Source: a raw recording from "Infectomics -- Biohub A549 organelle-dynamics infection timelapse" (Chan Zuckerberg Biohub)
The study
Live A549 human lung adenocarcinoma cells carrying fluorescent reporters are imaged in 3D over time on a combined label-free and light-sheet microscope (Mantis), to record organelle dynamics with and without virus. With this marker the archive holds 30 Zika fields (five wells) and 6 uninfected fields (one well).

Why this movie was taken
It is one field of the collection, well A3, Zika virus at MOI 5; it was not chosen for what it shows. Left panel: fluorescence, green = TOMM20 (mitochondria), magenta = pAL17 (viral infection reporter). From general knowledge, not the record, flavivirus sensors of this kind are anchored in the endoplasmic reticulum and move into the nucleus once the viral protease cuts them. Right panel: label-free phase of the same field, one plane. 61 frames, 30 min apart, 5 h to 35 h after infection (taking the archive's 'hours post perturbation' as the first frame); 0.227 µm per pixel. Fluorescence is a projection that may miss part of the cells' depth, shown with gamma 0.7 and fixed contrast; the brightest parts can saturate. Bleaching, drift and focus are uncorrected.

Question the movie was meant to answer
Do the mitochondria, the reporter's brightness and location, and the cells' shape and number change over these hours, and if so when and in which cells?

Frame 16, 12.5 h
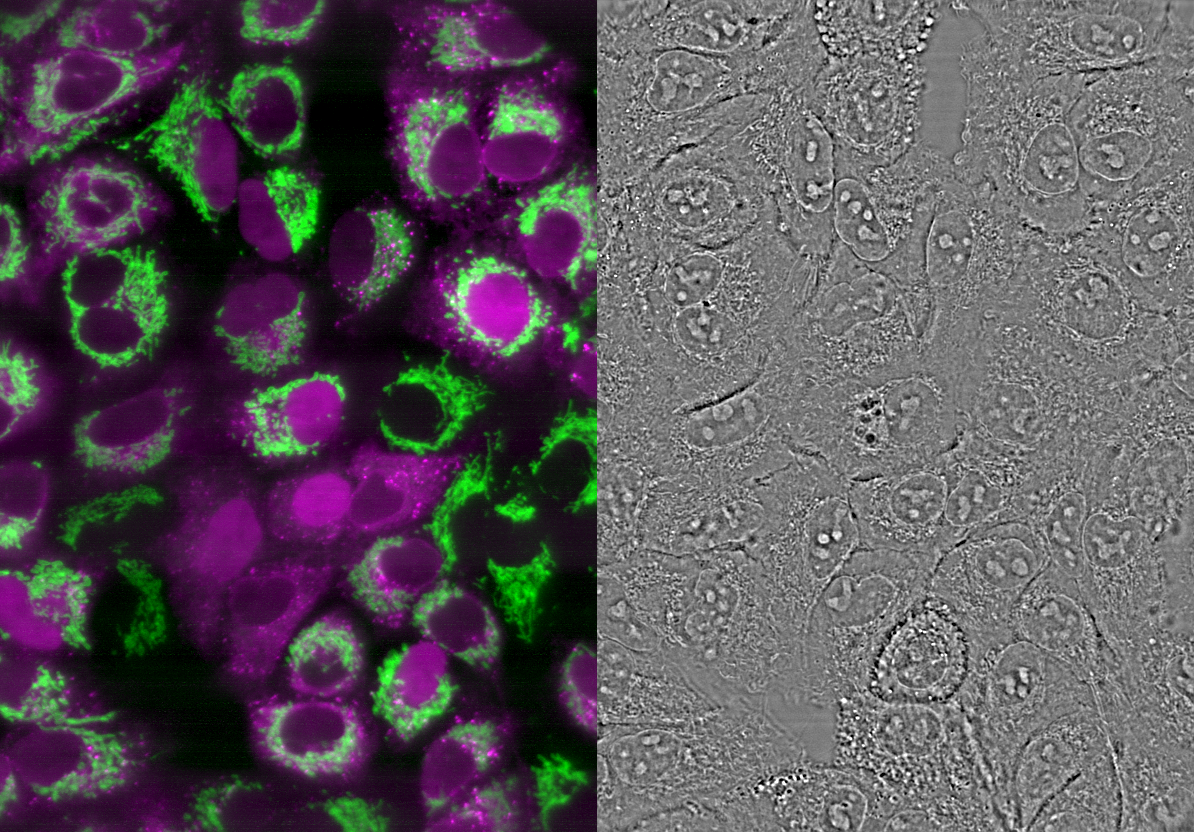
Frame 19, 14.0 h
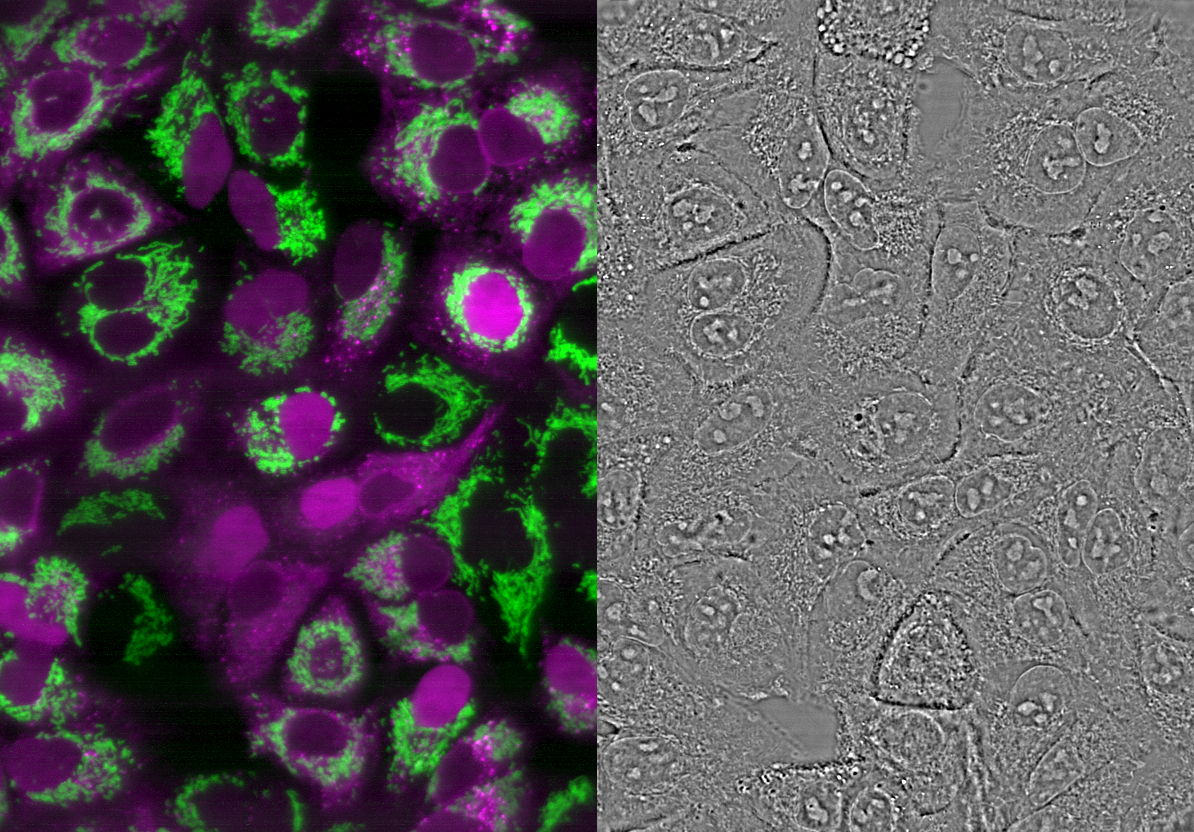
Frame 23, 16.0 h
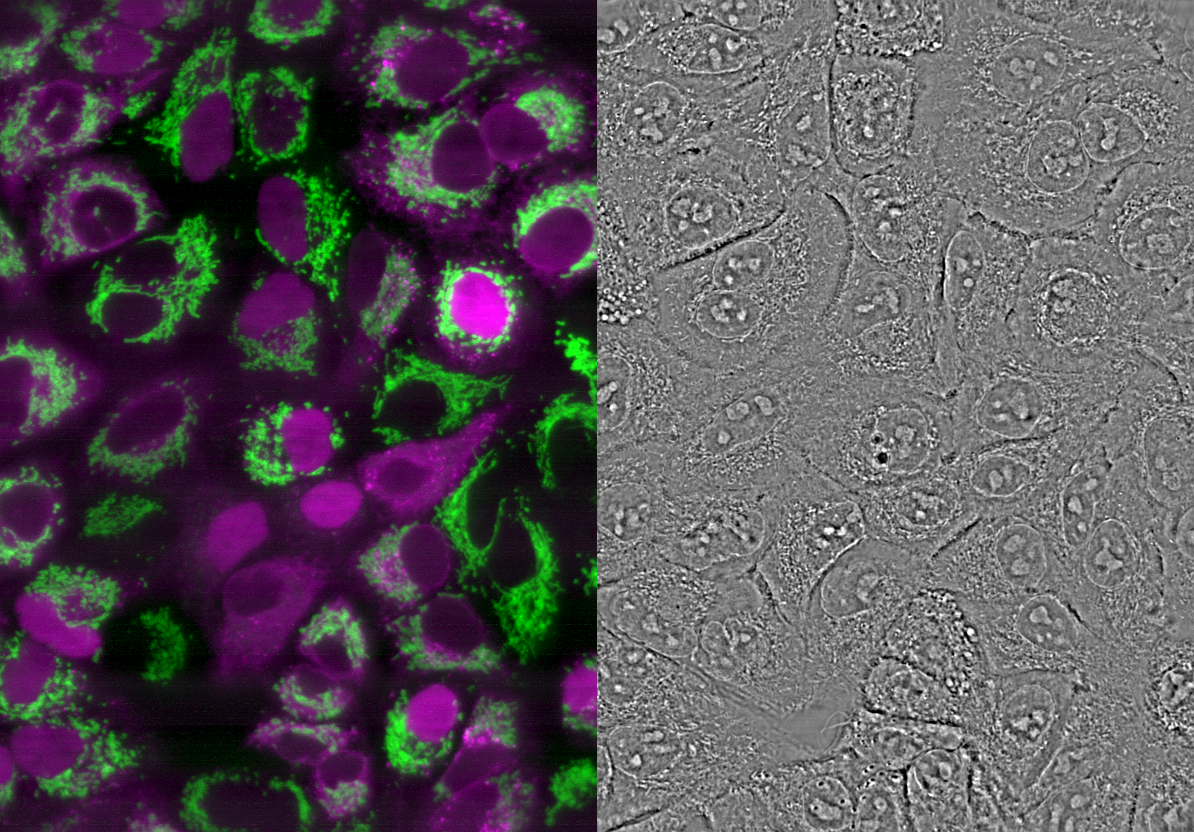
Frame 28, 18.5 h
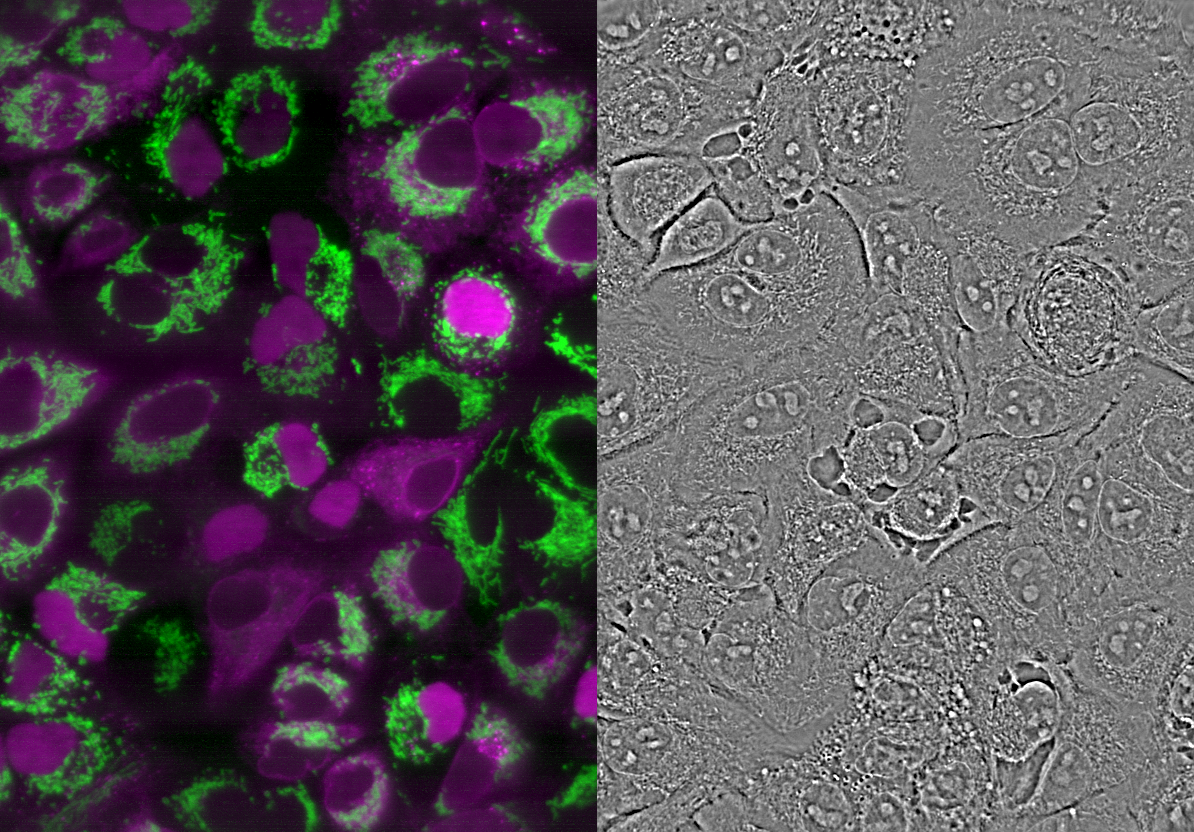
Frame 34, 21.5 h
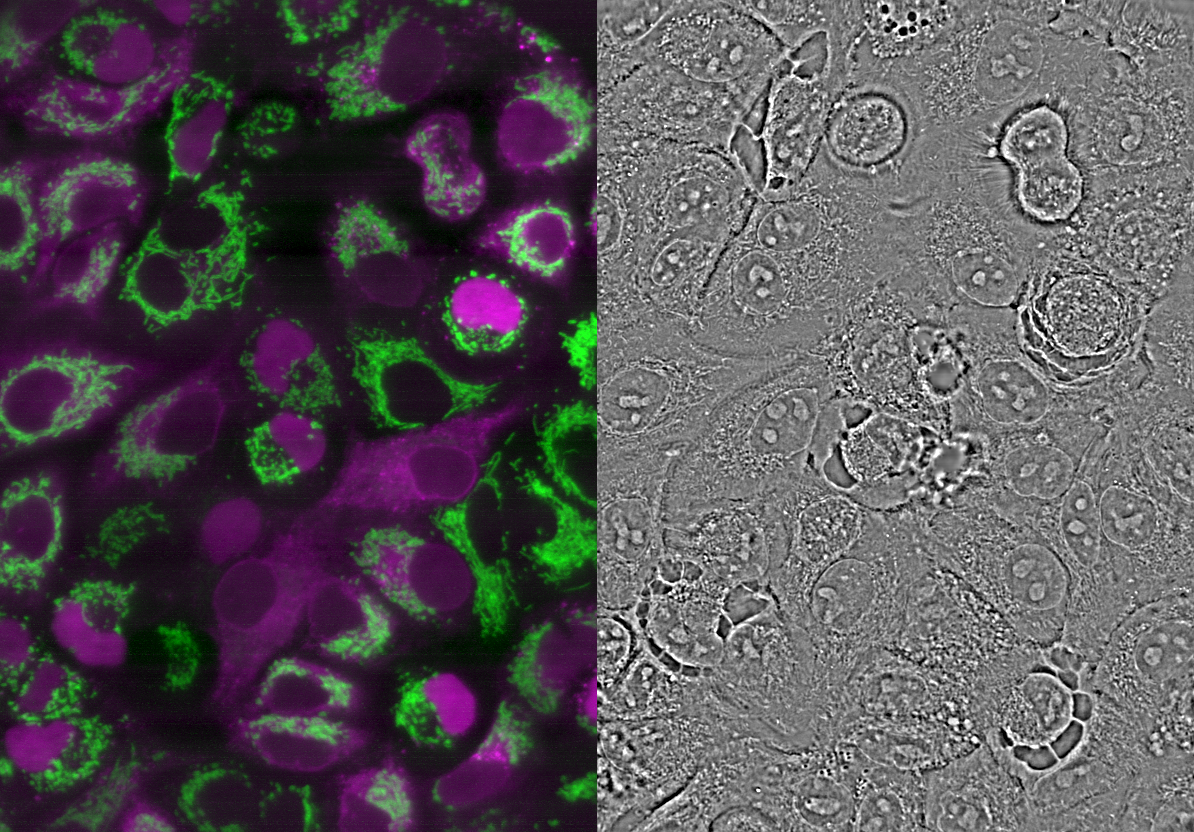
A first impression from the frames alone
Nuclei in several candidate infected cells become half-moons facing a reporter-poor, mitochondria-bordered zone. Seen: the notes treat indentation as a feature of a few cells, but across the movie it looks like a shared end state. The pAL17 nucleus loses its oval shape and gains a flat or concave face. A roundish reporter-poor area fills the rest of the outline, and short TOMM20 beads enclose nucleus and zone together. The beaded cell shows it early and keeps it until it rounds up near death. The right-hand cell has it clearly by about 21 h, after its nuclear rise. In phase at about 27-31 h the beaded cell shows one nearly circular outline that looks larger than its pAL17 half-disc, as if nucleus and zone form one body. Known: Zika replication membranes gather beside the nucleus. Inference: a stiff perinuclear compartment presses on the nucleus, which would give a morphological infection marker independent of reporter brightness. Vacuoles, or a nucleus seen edge-on in a rounded cell, remain possible.

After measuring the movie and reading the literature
Zika-infected nuclei dented by a neighbouring round body
In a minority of Zika-infected lung cells the nucleus becomes flattened or bean-shaped against a round, grainy body ringed by mitochondria, which looks like the already described Zika replication compartment beside the nucleus.

What could not be tested comes first: no viral, endoplasmic-reticulum or vimentin stain and no 3D stack is available, so neither the identity of the body nor any force on the nucleus is shown. The claim of a shared end state also fails: most reporter-nuclear cells are not clear cases.

Zika virus builds its replication compartment from endoplasmic reticulum beside the nucleus. The first reader proposed that nuclei here become half-moons against such a compartment. In a subset this is what the movie looks like. In the lower-left cell a round, granular body bordered by short mitochondria sits in the concavity of a crescent nucleus from about 16 to 29 h. The beaded cell has a flat face against a similar body by frame 22; the lower-edge and right-hand cells flatten later, around frames 28-34. The notched cell does not fit: its deep notch faces away from the zone. A binucleate cell has vacuole-like bodies instead.

I scored cells in shuffled order from mitochondria and phase, reporter hidden. At frame 34, 12 of 30 reporter-nuclear cells were clear, against 0 of 33 non-nuclear cells in the same Zika movies and 0 of 26 uninfected nuclei. The hand-found beaded and lower-left cells were only 'unsure' there, so the score misses real cases. At frame 55, with infected cells chosen by a program, 7 of 18 were clear against 0 of 23 uninfected. Every Zika movie opened has at least one clear cell; neither uninfected movie does, but both come from one well. Control cells do have flat mitochondrial caps and some lobed nuclei, so a flat face alone is no marker.

Among 32 tracked cells in three Zika movies, 7 became clear, 8 were unsure and 17 did not within 10 h (unmasked). Automated concavity gave no common rise across wells and no usable controls; phase texture in small disks did not separate zone from nucleus.

The partial-depth projection could turn overlap into a half-moon. The single phase plane shows the same boundary in the lower-left cell, but this was not settled for every counted cell.

The nearest paper opened, PMC8699624, already states that the nucleus is typically concave and bean-like beside the Zika viroplasm. PMC13288479 shows one-sided Zika replication clusters in A549 by 30 h. The record has no paper. I hold the replication-compartment reading at 0.8 for the clear cells only. What is left is a live, label-free view and a weak hint that denting can follow nuclear reporter entry by hours.

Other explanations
Fluid vacuole (about 0.08): body is granular, not smooth, in the lower-left and beaded cells; not excluded in the binucleate cell. Ordinary mitochondrial cap or juxtanuclear hollow (about 0.05): uninfected cells have flat-edged caps and some lobed nuclei, so a flat face alone is not specific; combined pattern 0/26 and 0/23. Projection or edge-on nucleus in a rounding cell (about 0.07): the fluorescence is a partial-depth projection and could make a nucleus over or under a body look like a half-moon; argued against in the lower-left cell, where the single phase plane shows the same concave boundary, but not excluded for the right ringed cell, whose late phase is coarse and ringed, nor for each counted cell. Pressure from a neighbour: probable for the notched cell's deep notch. The zone's 'reporter-poor' look is not independent evidence: once the reporter is cleaved the whole cytoplasm is expected to be poor in it (inference).

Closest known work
Nearest: PMC8699624 (opened). Zika in SNB19 astrocytoma: 79% of infected cells have a mature viroplasm at 24 h and 'the nucleus is typically distorted into a concave bean-like shape' beside it. Same feature; it has viral and ER stains that this movie lacks. Its Figure 1a-e and Movie S1 are cited for it (not viewable here). Differs: other cell line, fixed cells for the shape; TOMM20 border not found in passages read.
PMC13288479 (opened): West Nile and Zika in A549; replication vesicles gather on one side of the nucleus by 30 h within a vimentin cage; in West Nile infection mitochondria condense and colocalise with them. Same cell line and hours; nuclear dent not found in passages read; here mitochondria mostly border the body.
PMC10754076 (opened): live ER imaging of Zika compartments converging beside the nucleus; dent not found in passages read. PMC13517270 (opened): NS3 alone builds a similar structure at the nuclear edge; dent not found in passages read. PMC8435300, PMC12968617: abstracts only.
Left as new: only the live, label-free view in A549 and its single-cell timing.

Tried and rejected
Automated solidity and concavity depth in six movies: in the main movie median depth goes 0.10 (frames 16-30), 0.22 (31-45), 0.18 (46-61), but other Zika wells give no common rise (A4 0.16, 0.20, 0.20; B4 0.29, 0.18, 0.23; B3 0.24, 0.24, 0.27), outlines are clipped by mitochondria or merged, and only 3 control detections pass. Not used. Phase standard deviation in disks did not mark the zone: it was usually equal to or below the nucleus, probably because nucleoli dominate, so 'granular' rests on visual inspection. The notched cell was removed from zone-facing dents. Well B2 not opened (limit of five); a second uninfected well does not exist in the archive.

